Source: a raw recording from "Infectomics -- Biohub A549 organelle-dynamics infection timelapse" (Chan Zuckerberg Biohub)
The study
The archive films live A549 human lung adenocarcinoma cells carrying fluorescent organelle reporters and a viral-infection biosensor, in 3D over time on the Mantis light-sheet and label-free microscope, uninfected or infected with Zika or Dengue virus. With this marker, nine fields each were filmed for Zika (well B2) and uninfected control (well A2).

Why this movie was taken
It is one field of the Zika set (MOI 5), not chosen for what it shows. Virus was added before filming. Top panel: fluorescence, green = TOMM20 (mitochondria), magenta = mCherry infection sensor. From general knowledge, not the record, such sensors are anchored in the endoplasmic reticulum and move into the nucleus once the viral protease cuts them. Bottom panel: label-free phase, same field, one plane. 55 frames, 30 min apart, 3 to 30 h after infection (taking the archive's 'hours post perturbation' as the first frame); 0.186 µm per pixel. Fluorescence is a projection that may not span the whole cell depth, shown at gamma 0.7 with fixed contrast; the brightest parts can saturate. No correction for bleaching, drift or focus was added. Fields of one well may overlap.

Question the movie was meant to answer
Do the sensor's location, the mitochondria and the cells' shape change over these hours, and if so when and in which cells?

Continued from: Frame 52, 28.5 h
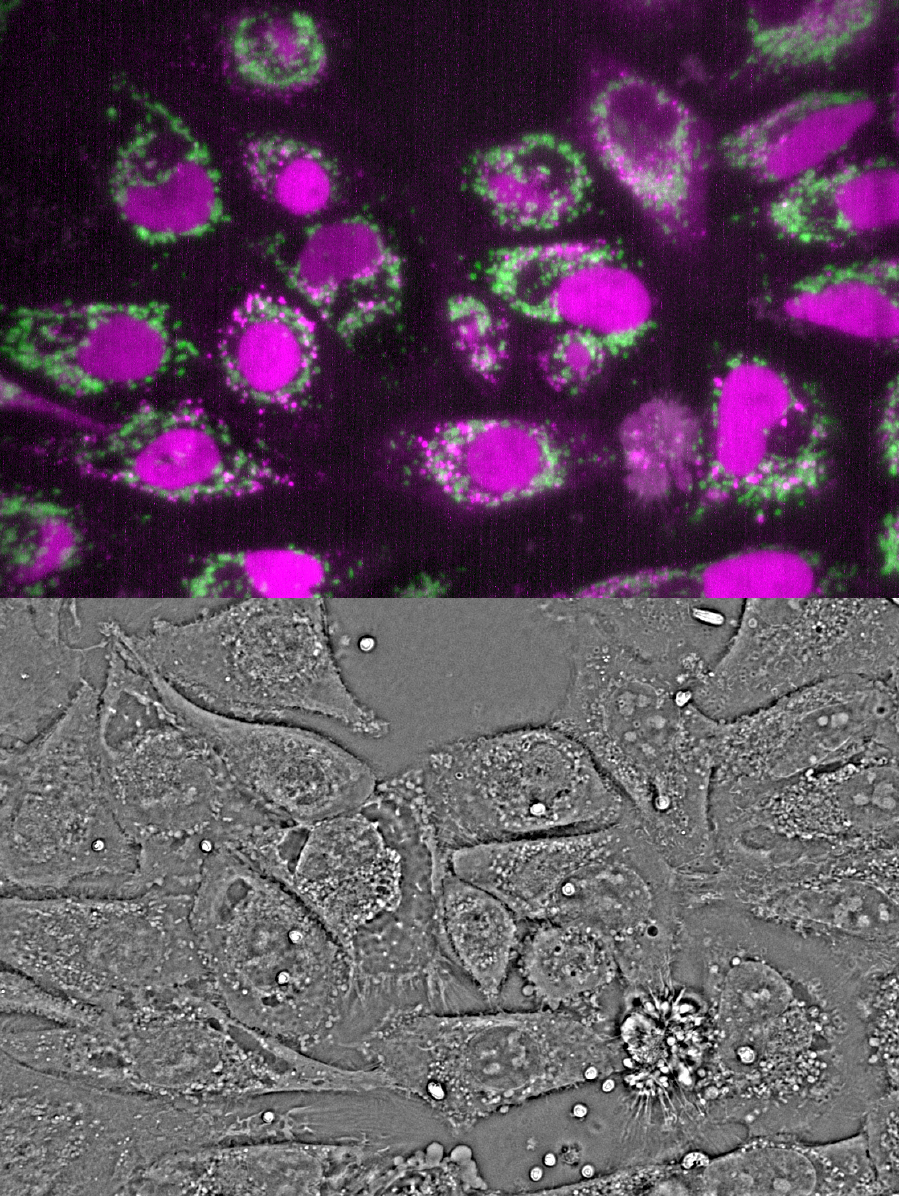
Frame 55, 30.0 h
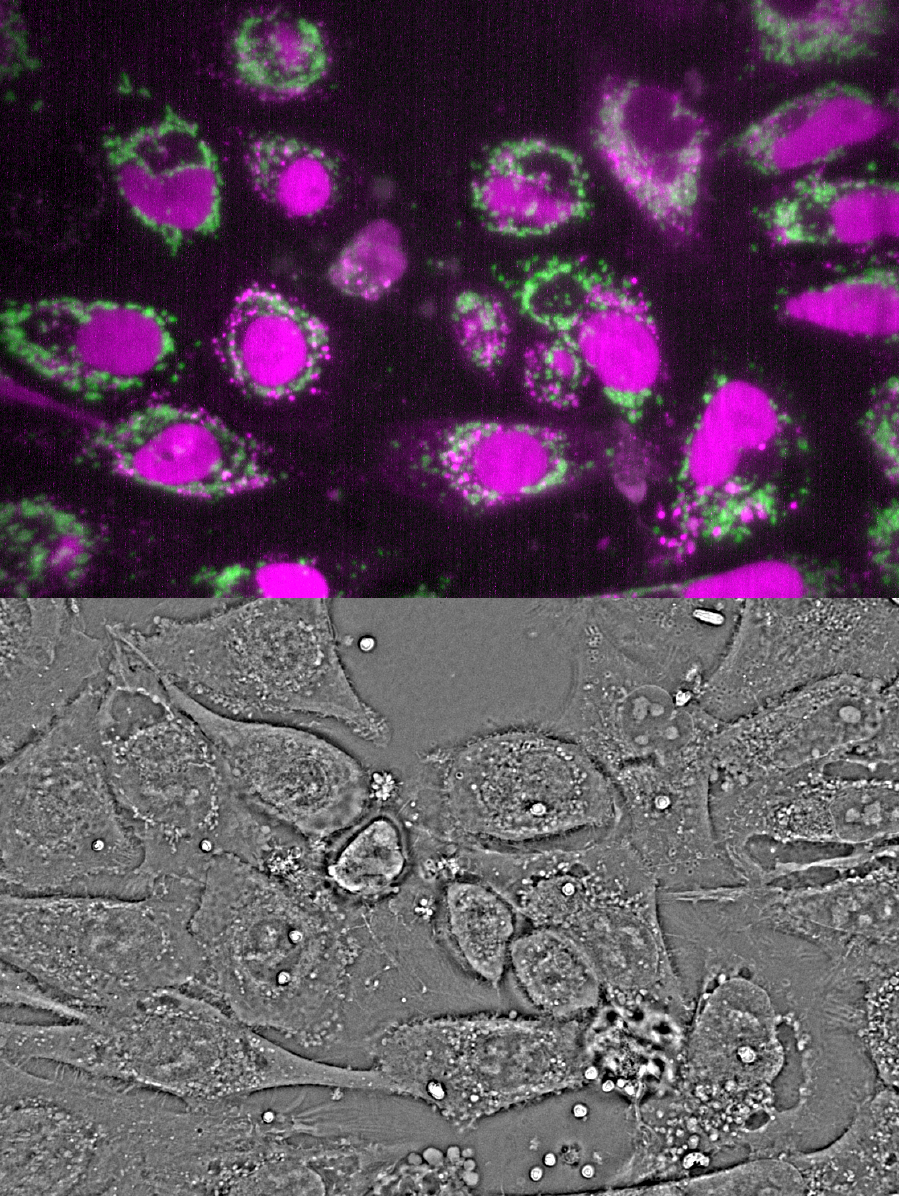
Another sensor-filled cell dies, the central one. It had been withdrawing from its margin since about 24 h, and at 28.5 h it is a retracted, beaded body with distinct mitochondria. By 29.0 h it erupts into blebs and its TOMM20 threads are lost, and by 30.0 h a compact refractile body holds the remaining sensor amid scattered fragments. Shrinkage and fragmentation favour apoptosis, though lysis remains possible. Its neighbour, the sensor-bright sister whose vacuoles had just collapsed, stays spread with a filled nucleus, so vacuolation did not commit that cell to death. The earlier casualty beside the lower gap loses most of its sensor and its refractile blebs collapse, suggesting its membrane now leaks, probably secondary necrosis.

The indented partner becomes stressed: mitochondria and swollen sensor puncta gather at its lower pole, and clear spaces open along its retracting margin. Beside the fourth-division daughters, another cell's mitochondria tighten into a ring around its juxtanuclear clearing, as expected around a replication compartment.

Most filled nuclei belong to surviving cells, and the cell right of the upper gap still keeps its nucleus darker than its rim. Infection thus apparently progresses asynchronously, and in the two late casualties sensor release preceded death by hours.

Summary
Zika translates its genome at the ER, where its protease NS2B-NS3 should release the mCherry sensor for nuclear import. TOMM20 reports mitochondrial layout. From 3 to 9.5 h the cells keep sensor out of their nuclei; five divide and a sixth, at the right edge, probably does. Another divides by 15.5 h, and a cell with an already filled nucleus rounds at 25 h and respreads, probably after mitosis. Nuclear sensor is first suspected near 11.5 h, during a focus or brightness shift that uninfected fields share, and is convincing from 12.5 to 16 h. By 23 h most clearly labelled nuclei are filled. Two sister cells fill about 7 h apart, by 19.5 and 26.5 h, so release is asynchronous. In several cells mitochondria come to rim a juxtanuclear clearing, possibly a replication compartment, from about 15 to 18 h. Some cells form vacuoles that later shrink. Three cells collapse, at 14 to 14.5 h on the lower edge and at 27 to 27.5 h and 29 h within the field, probably by apoptosis in the last two. Most cells survive to 30 h.

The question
Largely answered for the sensor. Nuclei are dark at 3.0 and 7.5 h, a subset is filled at 12.5 h, and most are filled by 23.0 and 30.0 h. In three uninfected fields nuclei stay dark to 30 h, whereas a second field of the infected well fills over the same hours, so release goes with infection and not with time in culture. At least one cell, a daughter of the 15.5 h division right of the upper gap, keeps its nucleus darker than its rim to the end. Mitochondria ring clearings in several cells by 23.0 h. Their shortening is less telling: TOMM20 pieces shorten over the same hours in uninfected fields too, by a simple length measure. Shape changes are mixed: early rounding is mitosis, blebbing and vacuolation are often survivable, and beaded margins also appear in an uninfected field. Collapsing cells appear in both infected fields and were not seen in the sampled control frames. Cells with little label cannot be scored, one control well cannot exclude a well effect, and no viral marker proves infection in any single cell.

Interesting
First, the sensor-bright sisters inherit similar sensor at 6 h yet release it about 7 h apart. Unequal inheritance of viral RNA, a later infection of one sister, or different antiviral responses could explain this. I am confident of the delay, not its cause. Many sister pairs should be tracked, with viral RNA imaging and late entry blocked.

Second, the clearing beside the indented nucleus persists for hours and takes sensor puncta and mitochondria to its rim. Zika replication compartments converge beside the nucleus in other cells [PMC10754076], but this nucleus was already notched by a sensor mass at 3.5 h, so the dent alone is not viral; a reorganised Golgi or centrosome region remains possible. Confidence is moderate. Staining for dsRNA, NS3, Golgi and centrosomes, or correlative electron microscopy, would decide.

Third, the upper-gap cell opens large vacuoles by 24.5 h and loses them by 26.5 h, and the first sister to release sensor also vacuolates and outlives its vacuoles, while the retracting cell beside it dies at 29 h. Vacuolation therefore need not commit a cell to death, although Zika vacuolation can end in paraptosis-like death in other cells [PMC6971992]. Reversal is clear, but its mechanism is a guess. Dextran uptake, an ER-lumen marker and a caspase reporter would separate macropinocytosis, ER swelling and apoptosis.

